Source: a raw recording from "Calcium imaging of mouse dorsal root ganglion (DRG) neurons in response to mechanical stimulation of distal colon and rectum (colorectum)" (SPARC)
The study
The authors map which dorsal root ganglion (DRG) neurons serving the mouse distal colon and rectum respond to mechanical stimuli (distension, mucosal shear) and to chemicals (acidic hypertonic solution, inflammatory soup), and where these neurons lie in thoracolumbar and lumbosacral ganglia.

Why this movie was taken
It is one of many recordings, across ganglia and stimuli. It shows the L1 DRG of a male mouse, 26.4 weeks, zymosan group (not explained further), ex vivo and still connected to the colorectum. VGLUT2 sensory neurons express GCaMP6f (brighter when calcium rises); widefield. The file name suggests graded distension (steps from 15 to 60 mmHg), but this is not certain; onset times are not recorded. "Lyr2" may mean a second focal layer. Top: fluorescence as deposited, reduced in size. Bottom: same field, aligned, each spot's rise over its baseline relative to its surroundings (black none, white 4%), lightly smoothed; it hides field-wide changes, and movement, focus shifts or debris can light it up. 175 frames, 0 to 34.8 s, one in 12 of 2100 kept, so brief events can be missed. Scale not recorded. Only a small share of the neurons serve the colon.

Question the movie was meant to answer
Do any neurons in this ganglion change calcium during colorectal stimulation, and if so which, when and where?

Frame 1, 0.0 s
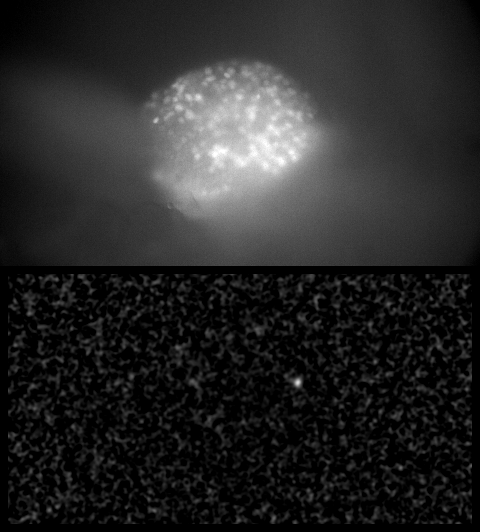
The L1 dorsal root ganglion houses the cell bodies of sensory neurons, each with one axon branch running to a peripheral target and another to the spinal cord. Here a minority reach the colorectum, where stretch of the wall should open mechanically gated channels in their endings and trigger spikes. Spikes travelling to the ganglion can invade the soma and open voltage-gated calcium channels; GCaMP6f then brightens within tens to hundreds of milliseconds and dims more slowly as calcium is cleared. Graded distension, if that is the stimulus, would recruit low-threshold afferents first and high-threshold ones at greater pressures.

Dozens of VGLUT2 somata glow at rest, packed in the ganglion, with blurred light from deeper cells. Resting brightness mixes indicator level, resting calcium and depth, so the brightest cells are not necessarily the active ones. Almost all sit near baseline, but one soma-sized spot near one flank of the ganglion is already clearly above its own baseline. This neuron probably has raised calcium, from spontaneous firing or a stimulus begun before the recording; with a single frame, a local focus shift remains possible. A fall with a calcium-like decay, or repeated rises, would support firing; nothing yet ties it to the colon.

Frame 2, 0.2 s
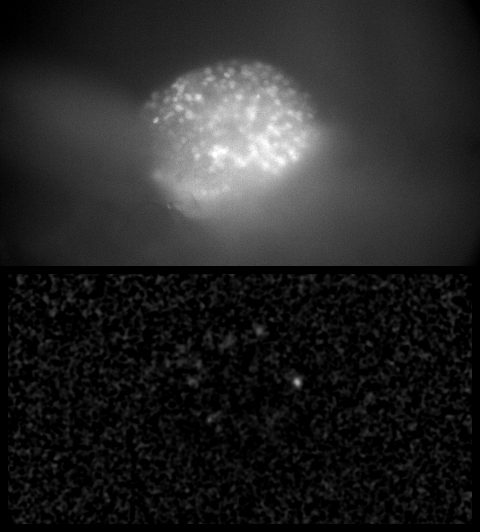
The flank neuron is already clearing calcium. It stays well above its baseline, but its signal has dropped by about a fifth in 0.2 s, and no other cell has clearly joined it. A fall at this speed fits the tail of a spike or short burst that began before the recording better than steady, ongoing firing, though two frames cannot exclude further spikes on a falling background. The ganglion has barely moved between the frames, so a displacement of the tissue is an unlikely cause; a small focus change at that cell is still possible.

A few faint, diffuse patches have appeared elsewhere over the ganglion, the clearest at its margin. They are barely above the background flicker and are not soma-shaped, so a slow focus or baseline offset probably explains them better than several neurons being recruited together. There is still no sign of a population response that would mark a distension step.

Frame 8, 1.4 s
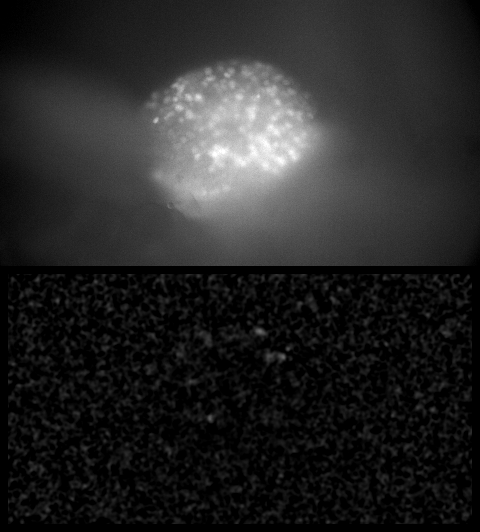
The flank neuron has stopped firing, or nearly so, and is clearing its calcium. Its signal falls smoothly, roughly halving by about 0.6 s, and is close to baseline by 1.0 to 1.2 s with no new rise in the sampled frames. This steady decay, confined to one soma while its neighbours stay flat, looks like GCaMP6f dimming as pumps and buffers remove calcium, and makes a focus shift less likely. It also favours the tail of a spike or short burst over the ongoing firing I considered at 0.2 s. The trigger preceded the recording, so spontaneous and evoked firing cannot be separated.

At 1.4 s two faint, adjacent spots appear among somata between this neuron and the ganglion's near margin. They may be one or two neurons starting a calcium rise, but a single frame cannot exclude slight movement. A weak patch at that margin has persisted without decaying, which fits a small focus offset better than a spike. No population response has appeared.

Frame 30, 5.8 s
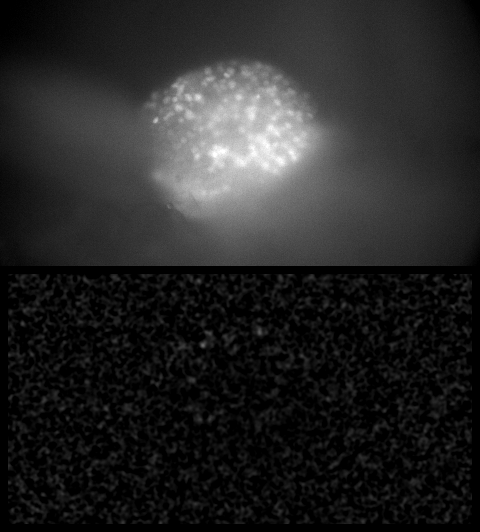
Three neurons have now fired, one of them repeatedly. The two adjacent spots of 1.4 s reach about 3% above baseline at 1.6 to 1.8 s and fall back within about half a second, one a little faster than the other. The ganglion does not move meanwhile, so a rise and decay in two compact somata fits a spike or short burst in each better than movement. Why two neighbours fired together is unknown: shared input, coupling or coincidence are all possible.

The flank neuron fires twice more, at the very same site as at 0.0 s. Its calcium peaks near 2.4 s, falls by more than half by 3.0 to 3.2 s, peaks again at 3.8 s and is nearly cleared by 4.4 s. Each rise is about 2%, smaller than at the start, so each probably reflects fewer spikes.

The margin patch persists without a rise and decay, still more like an offset than firing. The flank neuron's repeated bouts, with the tissue steady through the last of them, look like irregular ongoing activity; nothing yet marks a distension step.

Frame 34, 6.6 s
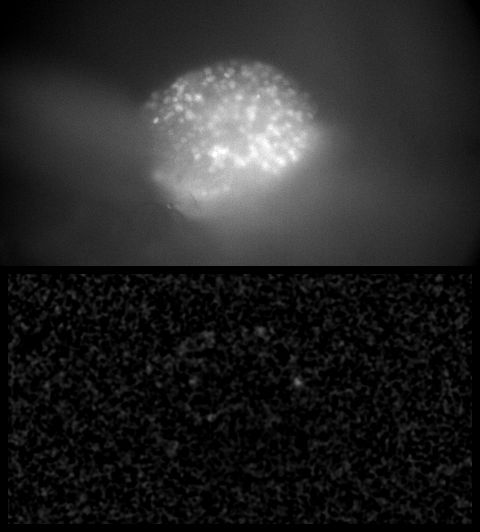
The flank neuron has fired again. This is the soma that was active at 0.0, 2.4 and 3.8 s: at baseline at 6.0 s, beginning to rise at 6.2 s, clearly raised by 6.4 s and slightly brighter at 6.6 s. An onset within a few tenths of a second, in one compact soma while its immediate neighbours stay flat, fits a spike or short burst reaching the cell body and opening calcium channels faster than the calcium can be cleared. The rise is only about 2%, so few spikes may be involved. The decay is still to come: a smooth fall over about a second would match its earlier bouts, while a plateau would suggest continued firing.

The whole ganglion shifts by a small fraction of a soma at about 5.8 s, just before this onset. Pull from the colorectum along the nerve could do that, and a stretch-driven afferent would start then. But this cell fired three times without any such shift, so one coincidence does not tie it to the colon. No other neuron is recruited.

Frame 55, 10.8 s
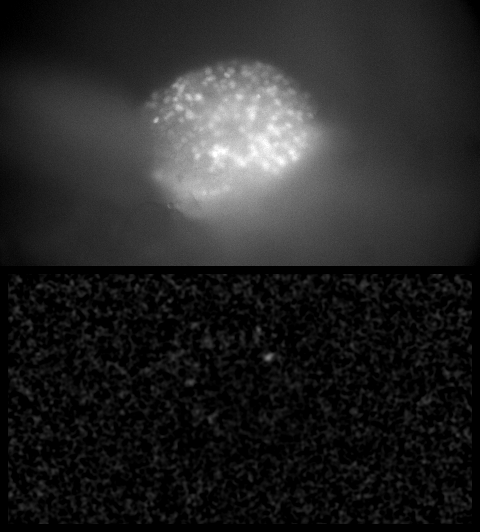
The flank neuron is firing in separate bouts. Its calcium is higher at 7.0 to 7.2 s, falls to about a third by 8.0 s and further by 8.6 s, then jumps to its strongest level so far at 9.2 s, about 4.5% above baseline, and is back near baseline by 10.8 s. Two rises with clearance between them, in the same soma with flat neighbours, fit separate short bursts much better than a focus offset. The larger second rise probably reflects more spikes, though sparse sampling may have missed the true peaks.

A second neuron fires at about 10.4 to 10.8 s. It is the inner one of the two neighbours that were active together at 1.6 s; this time its partner stays flat, so the two do not always fire together.

The small shift of the ganglion that began near 5.8 s reverses at about 10.6 s. Earlier work on colorectal afferents used distension steps of 5 s (PMC6513768), so this may mark a low-pressure step. No cell fires throughout it, and both active cells also fired before it, so neither looks driven by it.

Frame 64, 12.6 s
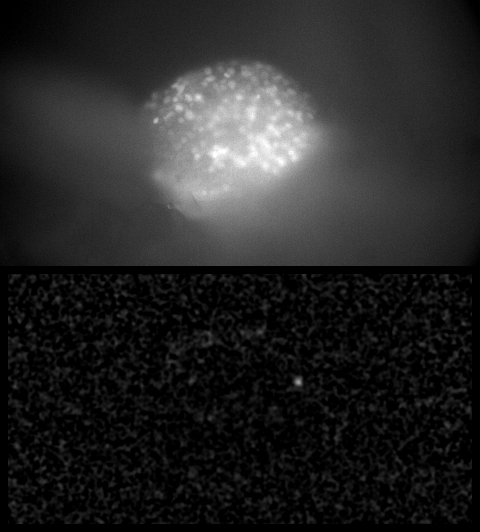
The flank neuron is firing again, and its calcium is building up rather than jumping once. It is flat at 11.6 s, clear by 12.0 s, level at 12.2 to 12.4 s and higher again at 12.6 s, while its neighbours stay near baseline. A single spike should peak within a few hundred milliseconds and then fade, so a rise in two stages over about 0.8 s fits several spikes whose calcium entry outpaces clearance. This is the same soma that fired at 9.2 s and before; its decay is still to come.

The soma raised at 10.8 s cleared more slowly than the flank neuron does: still over half its peak at 11.2 s, about a third at 11.6 to 12.0 s and near baseline by 12.4 s. A smooth decay of that kind supports a short burst there.

The ganglion shifts again at about 12.4 to 12.6 s, by roughly as little as before. The flank neuron began firing about half a second earlier, so this shift, if it marks a distension step, did not start the bout.

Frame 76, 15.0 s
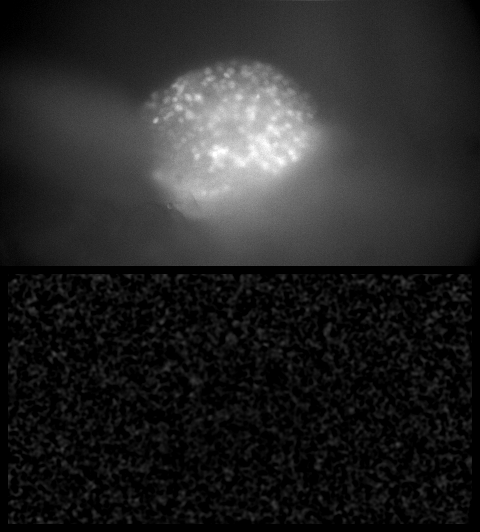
The flank neuron has stopped firing and is clearing its calcium. Its signal peaks at 12.8 s, halves by 13.4 s and is close to baseline by 13.8 s, supplying the decay I was waiting for. A build-up over about 0.8 s and a smooth fall within another second fit a brief train of spikes ending, with pumps and buffers then removing the calcium.

A different neuron probably fires in the dimmer, more sparsely populated end of the ganglion. A compact spot there is absent at 13.2 s, up by about 2% at 13.6 to 13.8 s, still at two thirds of that at 14.2 s and gone by 14.8 s. A fast rise and a decay lasting about a second look like a spike or short burst, and no shift of the tissue coincides with the rise; no soma stands out there at rest, so the cell may lie deeper or hold little indicator.

By 15.0 s no soma stands clear of the flicker. The ganglion stays slightly displaced, as it has been since about 12.5 s. If that marks a held distension, it is not keeping any visible afferent firing.

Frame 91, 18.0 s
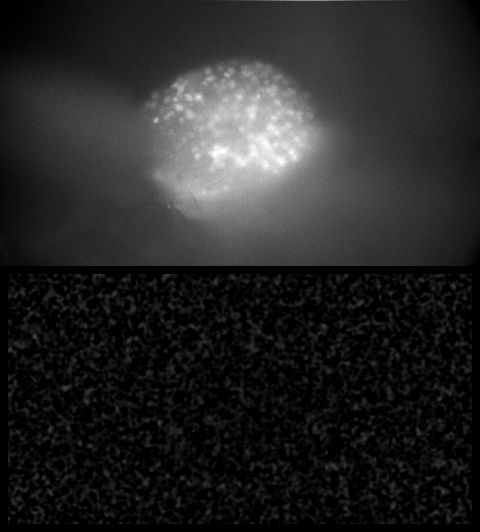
The ganglion is silent at this sensitivity: from 15.0 to 18.0 s no soma shows a clear rise and decay, including the flank neuron that had fired every one to three seconds until 12.8 s. Its calcium has stayed near baseline for more than four seconds, its longest pause so far. Its earlier transients lasted about a second, so similar ones should have shown here, although a single spike with a small, quickly cleared signal could be missed.

The ganglion drifts slowly and then shifts back at about 17.0 s, nearly five seconds after its displacement at 12.5 s. Two displacements of the same length, separated by about two seconds, look more like repeated distension steps pulling on the nerve than like random drift, though nothing here reports pressure.

If so, the second step passed without recruiting any neuron for longer than a single brief transient, and its end evoked nothing visible either. A three-second lull spanning both fits irregular, ongoing firing elsewhere in the movie better than activity driven by stretch.

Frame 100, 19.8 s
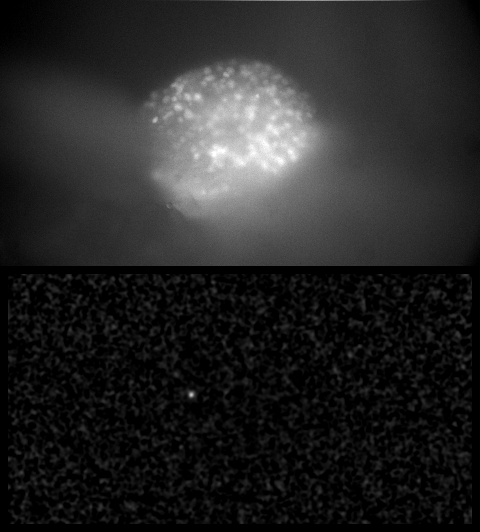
The lull ends with two neurons firing in turn. The flank neuron rises weakly, about 1%, at 18.4 to 18.8 s and is back at baseline by 19.2 s, probably one or a few spikes.

The ganglion is then displaced a third time, at about 18.8 to 19.2 s and roughly three times as far as before. A compact spot in the dimmer interior, on the side away from the flank neuron, begins to rise as this happens, is clear at 19.4 to 19.6 s and higher at 19.8 s, about 3% above baseline. Calcium is therefore still entering this soma faster than it is cleared, which fits a short train of spikes. An afferent crossing threshold at a stronger distension step would look like this. However, the spot is smaller than the other active somata and appears while the tissue has just moved, so debris or a local shift is not ruled out until it decays with the tissue still displaced.

The flank neuron fired before the displacement, so it was not responding to it. No other neuron has joined; continued activity over the next seconds would favour a held stimulus.

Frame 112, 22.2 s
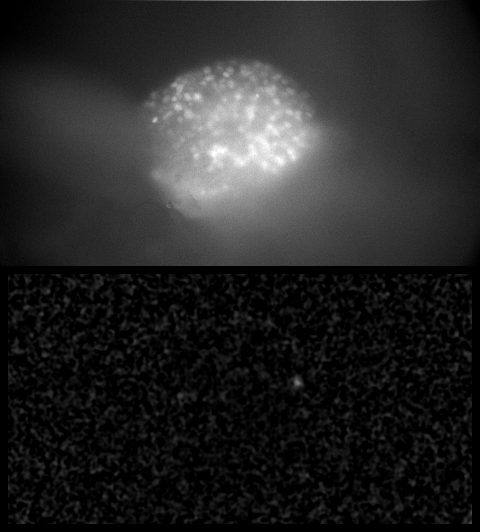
The interior neuron has stopped firing and is clearing its calcium. Its signal is still high at 20.2 s, below half by 20.6 s and nearly gone by 21.4 s. The ganglion stays displaced throughout, so a shift of the tissue would not explain the fall; a rise, a short hold and a decay fit a brief spike train. If the displacement marks a distension step, a rapidly adapting afferent would fire at its start and fall silent like this. In other work, splanchnic muscular afferents, whose cell bodies include those at L1, adapt faster to held distension than pelvic ones and are relatively rare (PMC6288476). One event is not enough to claim it.

The flank neuron fires again, on the opposite side of the ganglion. It begins to rise at 21.8 s and is at about 2.5% by 22.2 s, in the same soma as at 0.0, 9.2 and 12.6 s, while its neighbours stay near baseline. This comes about three seconds into the displacement, with nothing changing in the tissue, which fits its earlier irregular bouts better than a response to stretch.

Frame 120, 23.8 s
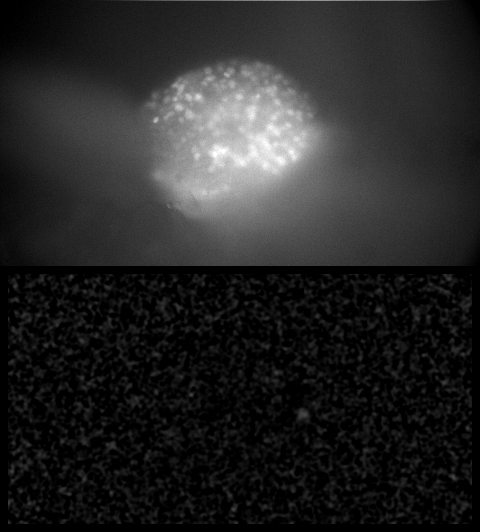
The flank neuron has stopped firing and cleared its calcium. Its signal is still high at 22.4 s, at half by 22.8 s and close to baseline by 23.2 s, the decay that supports a short burst at 22.2 s.

A different soma along the same edge, beside the brightest cluster and not seen active before, now has slowly rising calcium. It is already slightly raised by about 22.2 s, near 1% at 22.6 to 23.2 s and a little higher at 23.8 s. A climb this gradual would fit low-rate spiking whose calcium adds up, but a small focus drift at this edge could mimic it until a decay is seen.

The ganglion shifts back at about 23.6 s, again nearly five seconds after it was displaced. The new cell does not fall when this happens. If the displacement was a distension step, this neuron started firing late in it and continues after it ends, unlike an afferent that follows pressure closely. The interior neuron did not fire at the release. Two cells active in turn do not show that distension recruits them.

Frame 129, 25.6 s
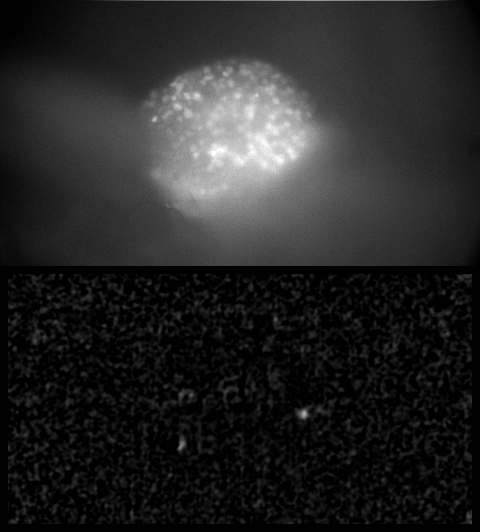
The neuron beside the brightest cluster is probably firing repeatedly, and its calcium is still accumulating. Its signal climbs from about 1% at 23.8 s to about 3% at 25.4 to 25.6 s, so the rise now spans more than three seconds, longer than any earlier one. Spikes arriving faster than pumps can clear the calcium would produce this climb. It rose while the ganglion sat back at rest from 23.6 to 25.2 s, so displacement did not cause most of it; only the steepest part, at 25.0 to 25.4 s, coincides with a new shift.

The interior neuron of 19.8 s fires again at the same site, more weakly. It peaks near 24.6 s, between two displacements, which weakens the idea that it answers only the onset of a step.

At 25.2 to 25.4 s the ganglion is displaced a fourth time and farthest, by about a fifth of a soma. Crescents then appear around fixed spots, probably dust on the optics. A new sliver in the dimmer end, away from the interior neuron, has a dark partner beside it, as a dark speck moving over bright tissue would give, so it is not evidence of firing.

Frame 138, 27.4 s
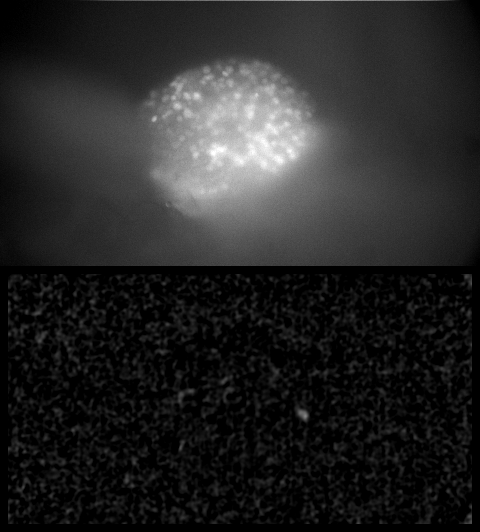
The neuron beside the brightest cluster has stopped accumulating calcium and may now be firing more slowly. Its signal holds roughly level from 25.4 to about 26.4 s, as if calcium entry and clearance were in balance, then declines by about a quarter to 27.4 s, remaining clearly raised. Other transients here cleared within about a second of starting to fall; five seconds above baseline with only a partial loss fits continued spiking at a falling rate, as in an adapting afferent or a spontaneous train winding down. The ganglion stays displaced throughout, so the decline does not come from the tissue moving back. The spot becomes more elongated by 27.2 s, so slight local movement may contribute, and a return to baseline is still needed.

The interior neuron clears the calcium of its second bout by about 26.0 s.

The sliver peaks at 26.0 s and fades by 27.4 s. Its narrow shape and dark partner mark a speck settling after the jump, not calcium clearing. The flank neuron stays silent, and no further soma joins, although this is the largest displacement; if it is the strongest distension step, recruitment here is minimal.

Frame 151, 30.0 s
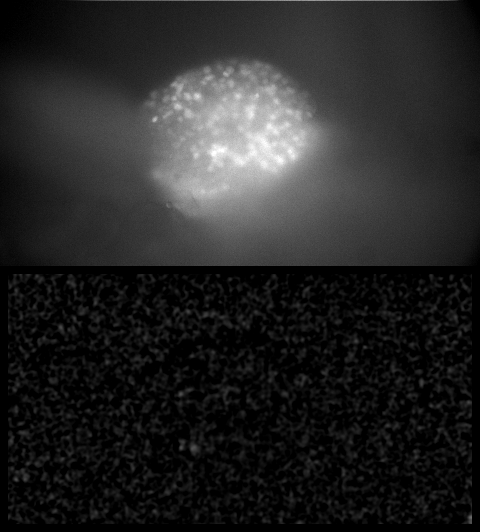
The neuron beside the brightest cluster has stopped firing and cleared its calcium. Its signal is still clear at 28.2 s, about a third of its peak at 28.8 s and near baseline by 29.2 s. This last fall takes about a second, like other transients, so the preceding seconds probably reflect continued spiking, not slow clearance. The bout lasted about seven seconds. It ended while the ganglion was still displaced, as the crescents persisting to 29.8 s also show, so neither movement nor the end of a step explains its stop; an adapting afferent or a spontaneous train both fit.

A second neuron fires sharply at 28.4 s. It is the outer one of the two neighbours that were active together at 1.6 s, rises by about 3 to 4% within 0.4 s and decays over about half a second, this time without its partner.

At 29.8 s a rounder spot rises in the dimmer end, where a cell fired at 13.8 s, just before the ganglion shifts back at 30.0 s; it is probably the same neuron. The smaller spot beside it lies where the sliver was, favouring the speck. No coordinated recruitment is visible.

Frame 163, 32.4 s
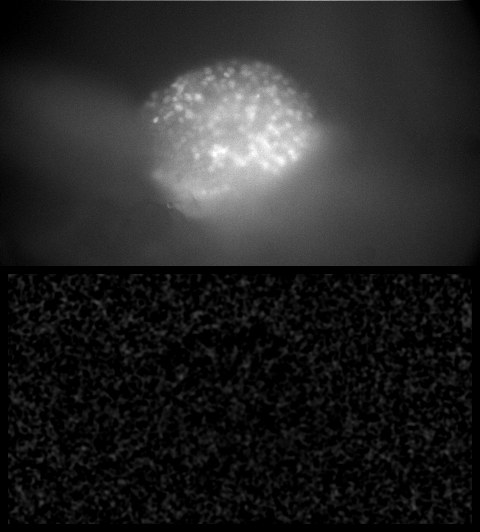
The ganglion falls quiet. The rounder spot in its dimmer end fades gradually, to about 40% by 30.8 s and into the flicker over the next second, as calcium clearing from a soma would. It returned at the site that was active at 13.8 s and began just before the tissue moved, so I would count it as a weakly active neuron. The smaller spot, at the speck's position, I would not count.

The ganglion is back near its resting position by 30.2 s, about five seconds after its largest displacement, and relaxes only slowly afterwards. If these displacements are distension steps, the last has ended, and its release evokes no visible burst.

The neuron beside the brightest cluster stays at baseline, so its long bout has not resumed. The flank neuron shows at most a trace of a rise at 30.0 s. A faint spot among other somata at 32.4 s is too close to the flicker to call. About two seconds without clear firing gives no support for a lasting after-effect of distension, though weak single spikes could be missed.

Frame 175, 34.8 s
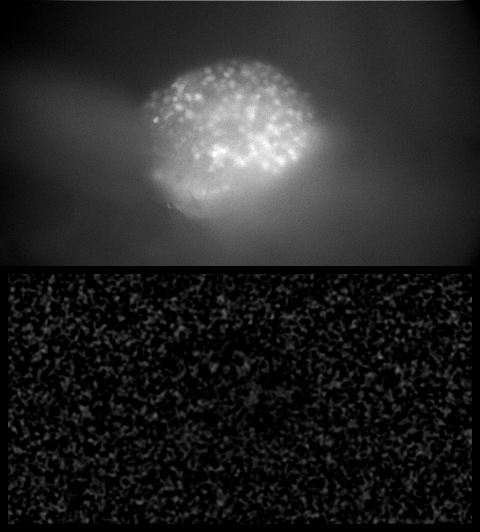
The ganglion ends nearly silent, with one weak transient in the flank neuron. Its site rises by about 1% around 33.0 s and is back at baseline by 33.6 s, probably a spike or two. A faint spot farther inside is raised at about the same time, by little more than the flicker, so it is only a possible cell. The neuron beside the brightest cluster stays at baseline, more than five seconds after its bout ended. The stronger flicker at 34.8 s extends equally beyond the ganglion, so it is noise, not calcium.

Over the whole movie, about six neurons probably fired. The flank neuron did so in seven clear bouts and at least two weak ones, before, during and between the ganglion's four displacements, which marks it as irregularly active by itself or driven by something other than distension. The others fired once or twice, apart from one bout of about seven seconds beside the brightest cluster. No displacement was followed by several cells rising together. Silent or deeper colonic neurons may have been missed.

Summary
L1 sensory neurons carry signals from peripheral endings, a minority of them in the colorectum, to the spinal cord. Spikes invading the soma admit calcium, which brightens GCaMP6f until pumps and buffers clear it. Most visible neurons stayed near baseline; about six probably fired. One flank neuron did so over and over: its calcium peaked at or before 0.0 s, then near 2.4, 3.8, 7.0, 9.2, 12.8 and 22.2 s, and weakly at 18.6 and 33.0 s. Two neighbours fired together at 1.6 s, then separately, the inner one at 10.6 s and the outer one at 28.4 s. A small interior cell fired at 19.8 s and weakly at 24.6 s, and one in the dim end at 13.8 and 29.8 s. The neuron beside the brightest cluster accumulated calcium from about 22 s, stayed high at 25.4–26.4 s and cleared by 29.2 s. Meanwhile the ganglion was displaced four times, at about 5.8–10.6, 12.5–17.0, 18.8–23.6 and 25.2–30.0 s, slightly in the first two and increasingly in the last two.

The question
The movie answers this partly. A few neurons do change calcium; the flank cell and the cell beside the brightest cluster are the strongest, with clear rises and decays in fixed somata. Whether the colon drove them is less clear. The displacements last nearly as long as the 5-s distension steps used in earlier work (PMC6513768). A second recording of this ganglion with the same presumed stimulus shifts at nearly the same times for three of the four, while a shear recording does not. They therefore probably mark the pressure steps, although no pressure is recorded. Against that timing, no neuron fired at every step or at every strong step. The flank cell fired before the first step and between steps, so it is probably not distension-driven. The long bout began late in the third step, grew between steps and ended before the fourth did, so it is at best loosely linked. The interior cell at 19.8 s followed a step onset, but fired again between steps. Convincing distension responders are therefore absent or very few in this plane; deep or weakly active ones could be missed.

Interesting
1. The flank neuron fires irregularly, at intervals of about one to several seconds, with calcium clearing between bouts and no relation to the presumed steps. This could be spontaneous firing, perhaps favoured by the zymosan treatment, or input from a non-colonic ending. I am confident about the repeats, not the cause. Recording without distension, then blocking conduction in the nerve, would locate the source.

2. The neuron beside the brightest cluster held calcium for about seven seconds, while others cleared within about one. Its rise is slow, but its final fall is as quick as others', which favours a long spike train over slow clearance. Repeated pressure steps with simultaneous single-fibre recording would show whether stretch starts it.

3. The ganglion's displacement looks like a built-in record of the stimulus: four excursions of nearly five seconds, the last the largest. Distension probably pulls on the attached nerve. It also creates false signals, such as the crescents and a sliver with a dark partner at 25.6 s. Comparing full-rate displacement with logged pressure would test it, and could recover onset times for recordings that lack them.

